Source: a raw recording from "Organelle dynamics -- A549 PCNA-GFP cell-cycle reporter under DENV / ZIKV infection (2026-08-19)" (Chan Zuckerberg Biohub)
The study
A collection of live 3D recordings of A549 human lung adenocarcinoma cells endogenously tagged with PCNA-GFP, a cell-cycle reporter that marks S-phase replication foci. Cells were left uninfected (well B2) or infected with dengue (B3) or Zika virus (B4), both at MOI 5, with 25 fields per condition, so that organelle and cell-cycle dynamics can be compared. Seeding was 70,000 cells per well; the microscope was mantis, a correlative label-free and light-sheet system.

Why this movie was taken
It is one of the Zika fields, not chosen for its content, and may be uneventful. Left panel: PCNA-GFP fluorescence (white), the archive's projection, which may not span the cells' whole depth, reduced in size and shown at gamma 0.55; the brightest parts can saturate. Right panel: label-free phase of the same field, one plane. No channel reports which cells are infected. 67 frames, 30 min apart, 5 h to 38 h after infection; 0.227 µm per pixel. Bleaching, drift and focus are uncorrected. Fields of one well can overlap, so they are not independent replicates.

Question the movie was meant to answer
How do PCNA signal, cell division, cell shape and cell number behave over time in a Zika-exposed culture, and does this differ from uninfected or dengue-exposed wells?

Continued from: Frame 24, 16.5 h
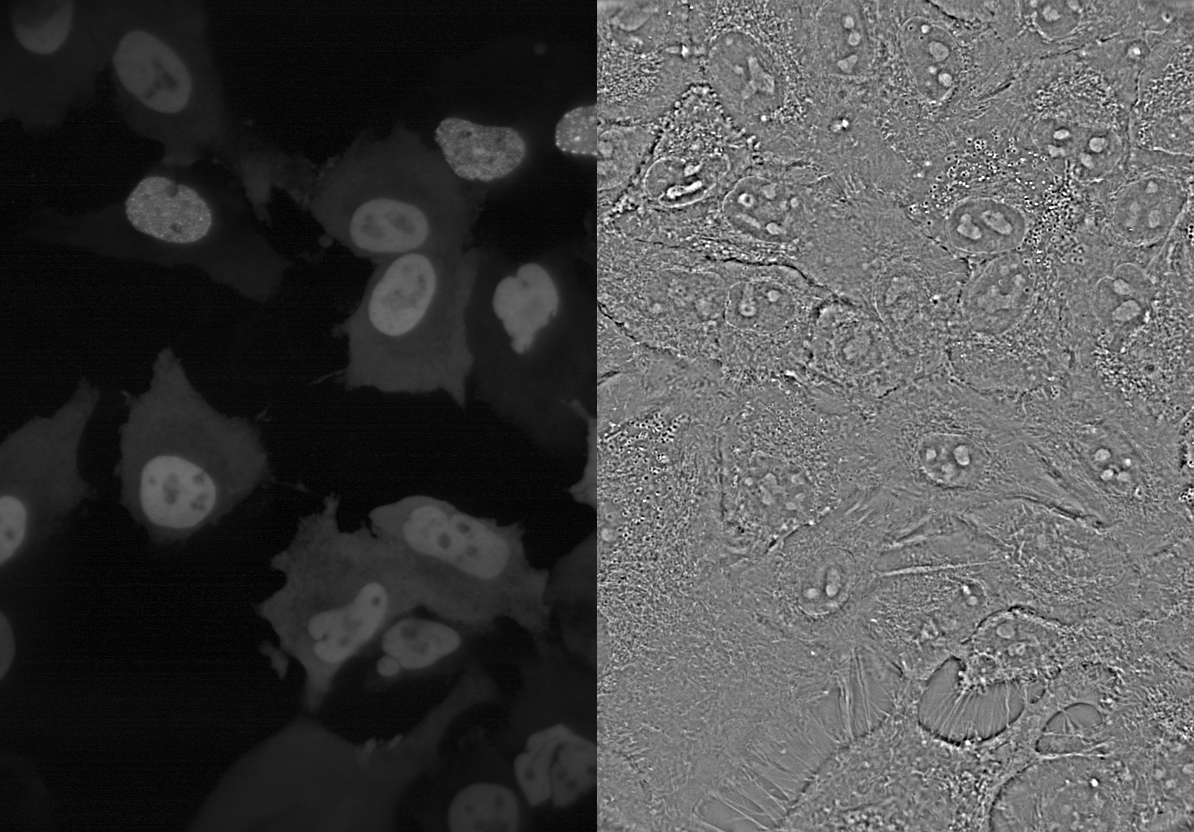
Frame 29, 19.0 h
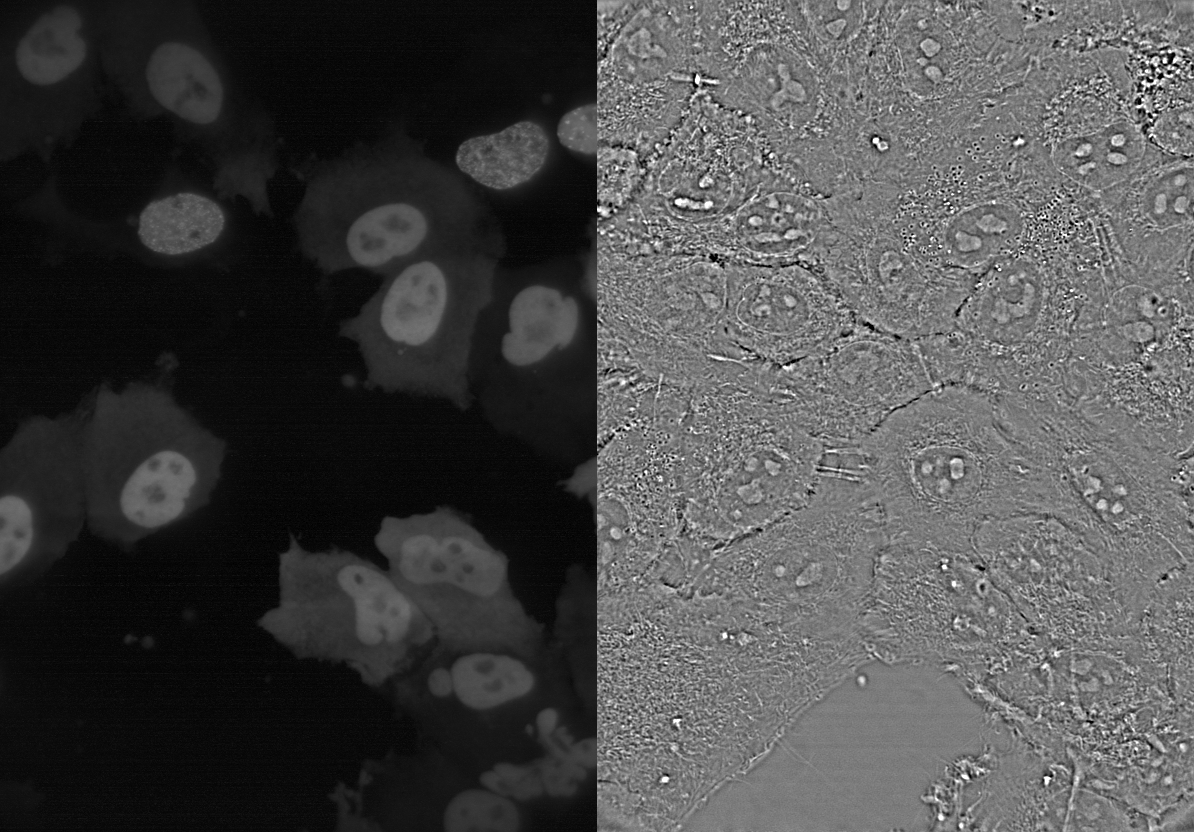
The cell entering mitosis at the bottom edge keeps rounding. By 17.0 h it has retracted on long fibres, and by 17.5 h only a rounded margin is in view. It is gone from the field by 18.0 h, so mitosis remains the best reading, but its division was not seen. It leaves a patch of bare substrate that neighbours have not filled by 19.0 h.

Elsewhere the cycle moves slowly. The two upper nuclei are still granular after about 7.5 to 8 hours without coarse late-S clusters: one stays sharply punctate, while the other's foci have faded to a fine grain. This need not mean stalled forks, since S phase commonly lasts this long. The smooth daughter nuclei show no foci, consistent with continued G1.

The lobed lower-right nucleus is now divided more deeply, resembling a chain of lobes. Lasting envelope damage from a faulty mitosis is one possibility, early death another. By contrast, the indented nucleus at the right edge loses its lower bulge, perhaps as cytoskeletal load shifts. At the upper-right edge, the cell whose nucleus is finishing replication becomes compact and coarsely granular, as does a PCNA-dim cell at the left edge, more likely through stress than mitosis because the first keeps an intact nucleus.

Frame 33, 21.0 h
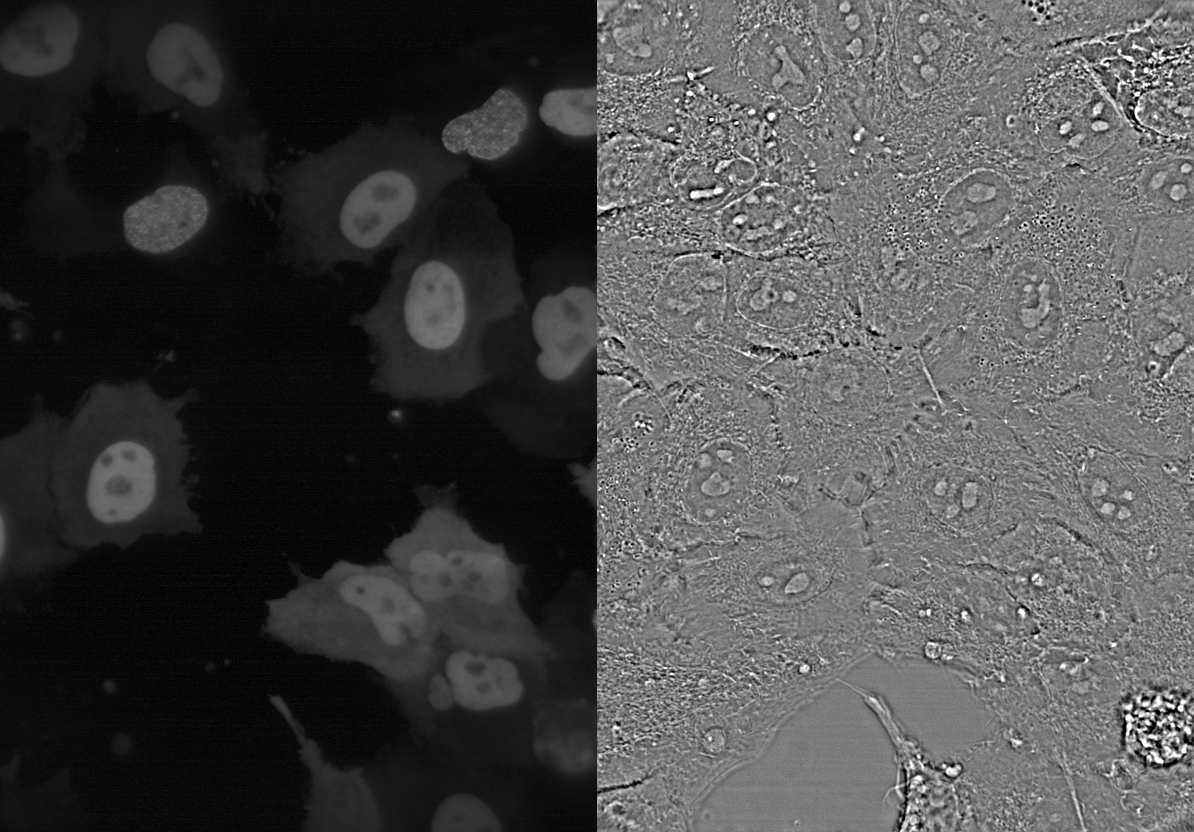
The cell with the chain-like, lobed nucleus is probably dying, about six hours after its mitosis. Between 19.0 and 19.5 h its distinct PCNA-GFP nucleus gave way to a dim, mottled signal, and the cell contracted into a coarse, granular body that tightened into a ball by 20.5 h. It has neither divided nor respread by 21.0 h, so apoptosis fits better than mitosis. The preceding nuclear lobing was therefore probably damage or early death, but Zika, a faulty division and spontaneous loss remain indistinguishable.

Elsewhere, replication continues. The upper-edge nucleus loses its last large dots by about 20.0 h, completing S phase, although its cell stays compact and granular. Of the two upper nuclei, one remains clearly punctate after roughly ten hours, whereas the other keeps only a fine grain.

A PCNA-positive cell at the bottom edge extends a long process across the bare patch by 21.0 h, apparently migrating into free space; its parentage is unknown. The indented right-edge nucleus regains its lower bulge, so that earlier rounding was reversible.

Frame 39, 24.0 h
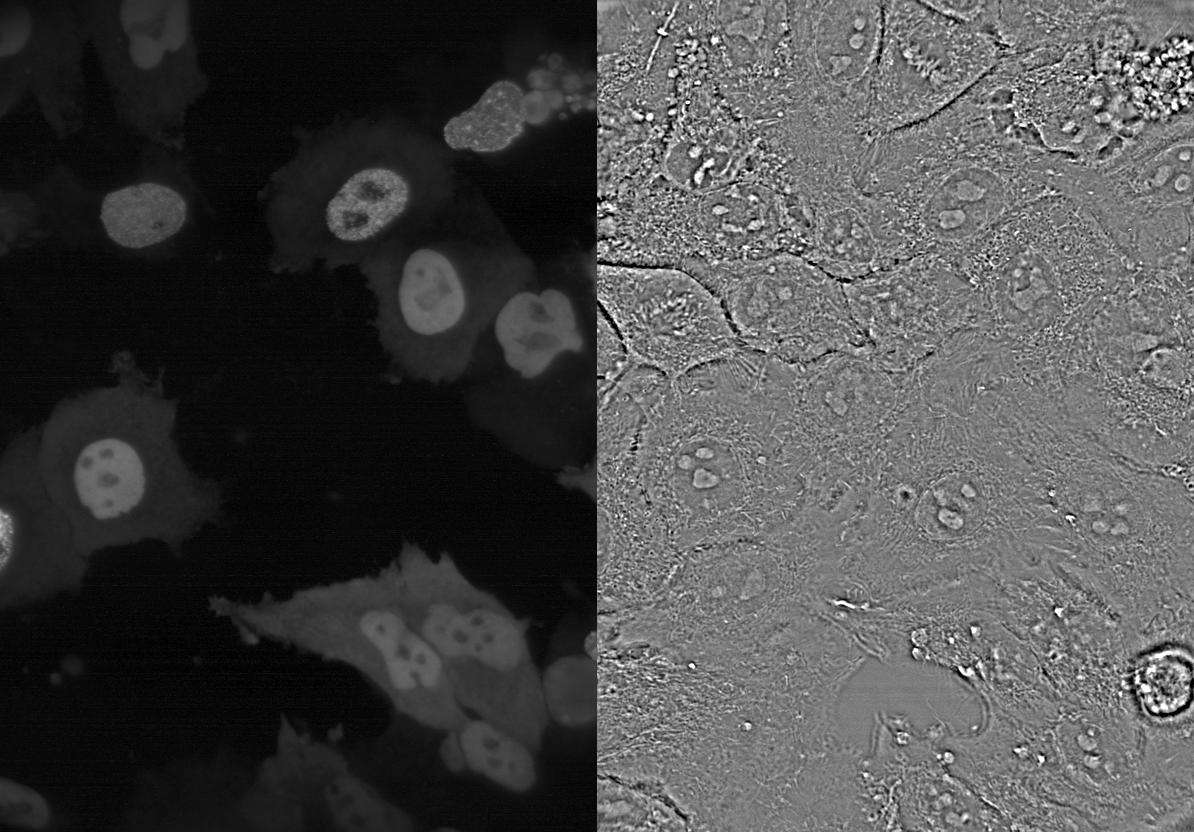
Death and proliferation now run side by side. The smooth nucleus at the upper-right edge was intact at 23.0 h, had lost its clear outline by 23.5 h, and by 24.0 h its PCNA-GFP lies in a cluster of round bodies over a coarse, granular cell. This rapid fragmentation fits apoptosis. The same cell finished S phase by about 20.0 h and had been compact and granular since about 19.0 h, so it declined for over four hours and died without mitosis; the cause is unknown. The earlier dying cell stays a tight ball without dividing or respreading, which strengthens that reading.

Other cells keep cycling. The two daughters of the cell that divided by 11.5 h have stayed side by side and now part ways: one filled with foci by 22.0 h, entering S phase after a G1 of about ten hours, while its sister stays smooth. A left-edge nucleus also shows foci. One PCNA-dim cell rounded at 22.5 h and reflattened by 23.0 h, probably dividing; at 24.0 h two more show condensed chromosomes.

Of the two long-replicating upper nuclei, one is still clearly punctate after about 13 hours; the other has faded almost to the smoothness of a non-replicating nucleus without passing through coarse clusters. Slowed or incomplete replication is plausible. Spreading neighbours have closed much of the bare patch.

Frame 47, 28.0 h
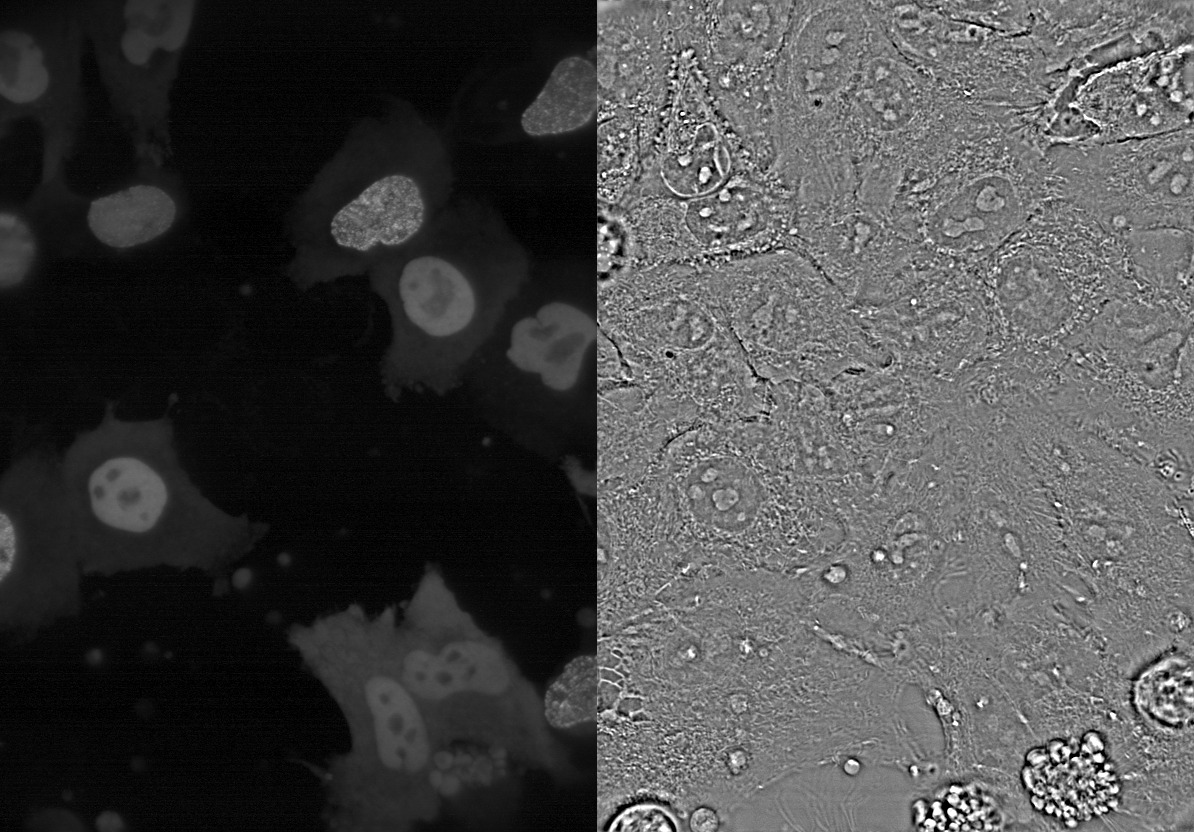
Death is becoming more frequent while division continues. The cell with a small body beside its nucleus, the micronucleated daughter followed earlier, was intact at 27.5 h, about 16.5 hours after its birth. By 28.0 h it has collapsed into a grape-like mass, with its PCNA-GFP broken into round bodies, which fits apoptosis. The migrating cell at the bottom edge suffered the same fate: still flat at 26.5 h, it is a cluster of blebs by 27.0 h, reopening bare substrate. In other A549 work Zika-induced apoptosis is mostly reported around 48 h (PMC8835863), so death at 27 to 28 h is early for that course, and the movie cannot separate virus from chromosome damage or other stress.

Mitosis remains fast. One cell with condensed chromosomes was cleaving by 24.5 h, and its daughters respread by 25.5 h. Two PCNA-dim central cells, one at metaphase and one apparently cleaving at 26.0 h, had flattened by 26.5 h.

The nucleus that entered S phase by 22.0 h keeps abundant foci that now also fill the regions left dark earlier, normal progress over six hours. Of the two long-replicating nuclei, one remains punctate after about 17 hours; the other is now almost smooth.

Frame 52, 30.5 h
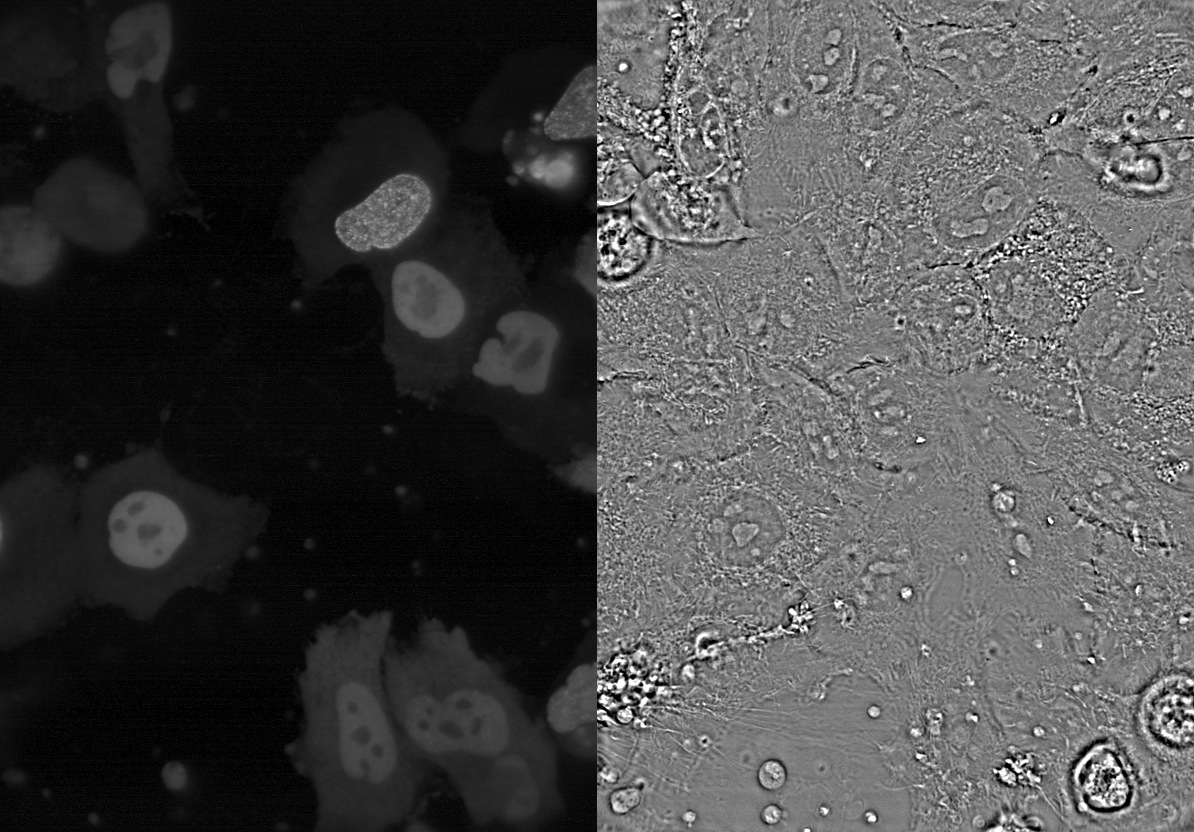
Death is now spreading through clusters of neighbouring cells. In the upper-left group, one PCNA-positive cell dims and collapses into blebs by 28.5–29.0 h. Its neighbour is the long-replicating cell whose foci had faded: its nucleus shrinks by 29.0 h, turns patchy by 29.5 h, then releases dim PCNA-GFP through a smooth, swollen body. It therefore died about 18 hours after entering S phase without dividing. That sequence fits apoptosis followed by secondary necrosis, with membranes probably starting to leak. A PCNA-dim cell at the lower-left edge collapses by 30.0 h, leaving a granular strand and bare substrate. The grape-like cell at the bottom loses most of its PCNA signal by 28.5 h and becomes a compact body by 29.5 h. Late Zika killing is plausible, but stress shared by neighbours would look similar.

Division persists: a PCNA-dim cell at the right retracts by 28.5 h, is rounded at 29.0 h and has respread by 29.5 h, probably after dividing. The upper-central nucleus still carries foci after 8.5 hours. Its smooth-nucleus sister's cytoplasm turns coarsely granular from 29.5 h, perhaps early stress.

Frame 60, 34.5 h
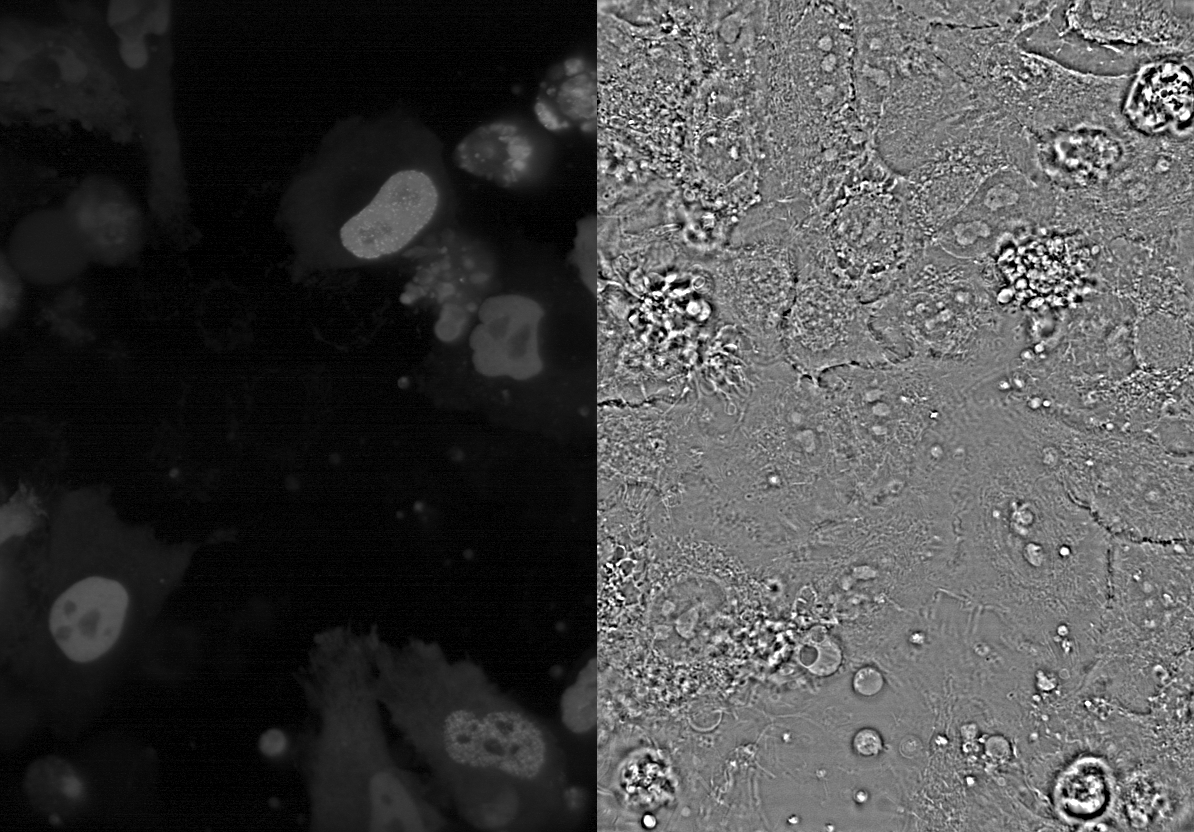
Apoptosis now takes cells whose cycles had looked normal. The smooth-nucleus sister of the upper-central replicating cell had been granular since 29.5 h. It pulls in its margins by 33.0 h, its nucleus breaks into lobes by 34.0 h, and by 34.5 h it is a grape-like mass with PCNA-GFP in round bodies. The granularity was therefore probably early damage, with about four hours of slow decline before rapid collapse. A PCNA-dim cell at the left edge blebs by 31.5 h. At the upper-right edge, the second long-replicating cell is still punctate at 32.5 h and fragments by 33.0 h, after about 21 hours with foci and no division. Late Zika killing remains plausible but unproven.

Survivors still cycle. A PCNA-dim central cell shows a ring of condensed chromosomes at 33.0 h, as in prometaphase seen end-on, and by 34.0–34.5 h two daughters with a boundary between them are respreading. A left-edge cell that retracted on fibres over the same interval probably divided too. A lobed nucleus near the bottom fills with foci by 31.0 h, entering S phase, and keeps them to 34.5 h. The upper-central nucleus loses most foci abruptly between 34.0 and 34.5 h, after about 12.5 hours. That could end S phase, although no coarse late clusters came first.

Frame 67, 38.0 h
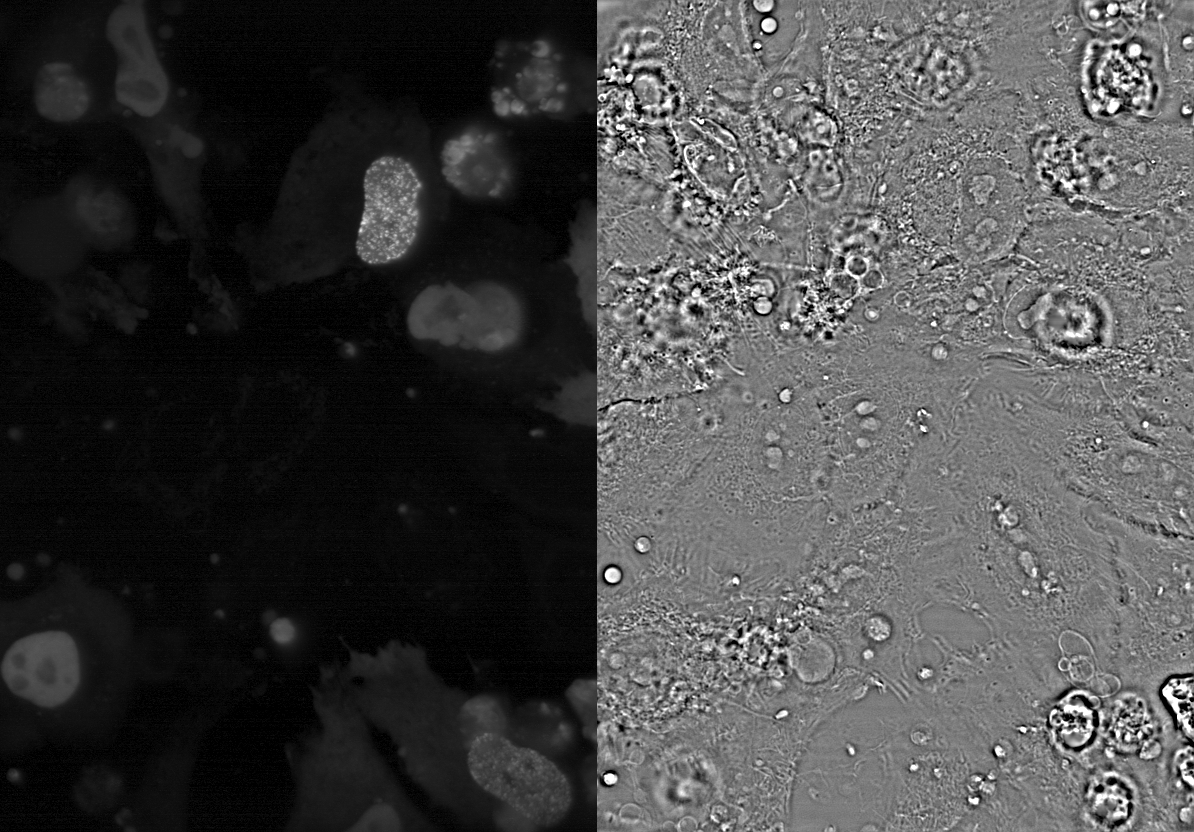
Cell loss accelerates while some neighbours still replicate DNA. The upper-central nucleus is smooth with fine dots at 34.5 and 35.0 h, fills with PCNA foci again by 35.5 h and keeps them to 38.0 h. It is the same nucleus throughout, keeping its size and most of its nuclear PCNA, while foci in the bottom nucleus stay sharp, so clamps probably left and reloaded within about an hour. No mitosis intervened, and no G1 could fit. A transient pause in replication, a second round of replication, or PCNA recruitment to damage are all possible. The bottom nucleus still carries foci seven hours after entering S phase.

The dying sister gathers its fragments into one body by 35.0–36.0 h, then rounds into a smooth ball that by 37.0 h lies over the far side of its lobed neighbour's nucleus. Engulfment or simple overlap would both fit. A granular PCNA-dim central cell collapses by 36.0 h, and beside it the pair born in the last central mitosis also appear to bleb, one by 37.0 h and the other by 37.5 h, so a completed division did not protect them. A PCNA-positive upper-left cell collapses by 37.0 h, then compacts. This clustered late death fits Zika, but with infection unmarked the cause remains unproven.

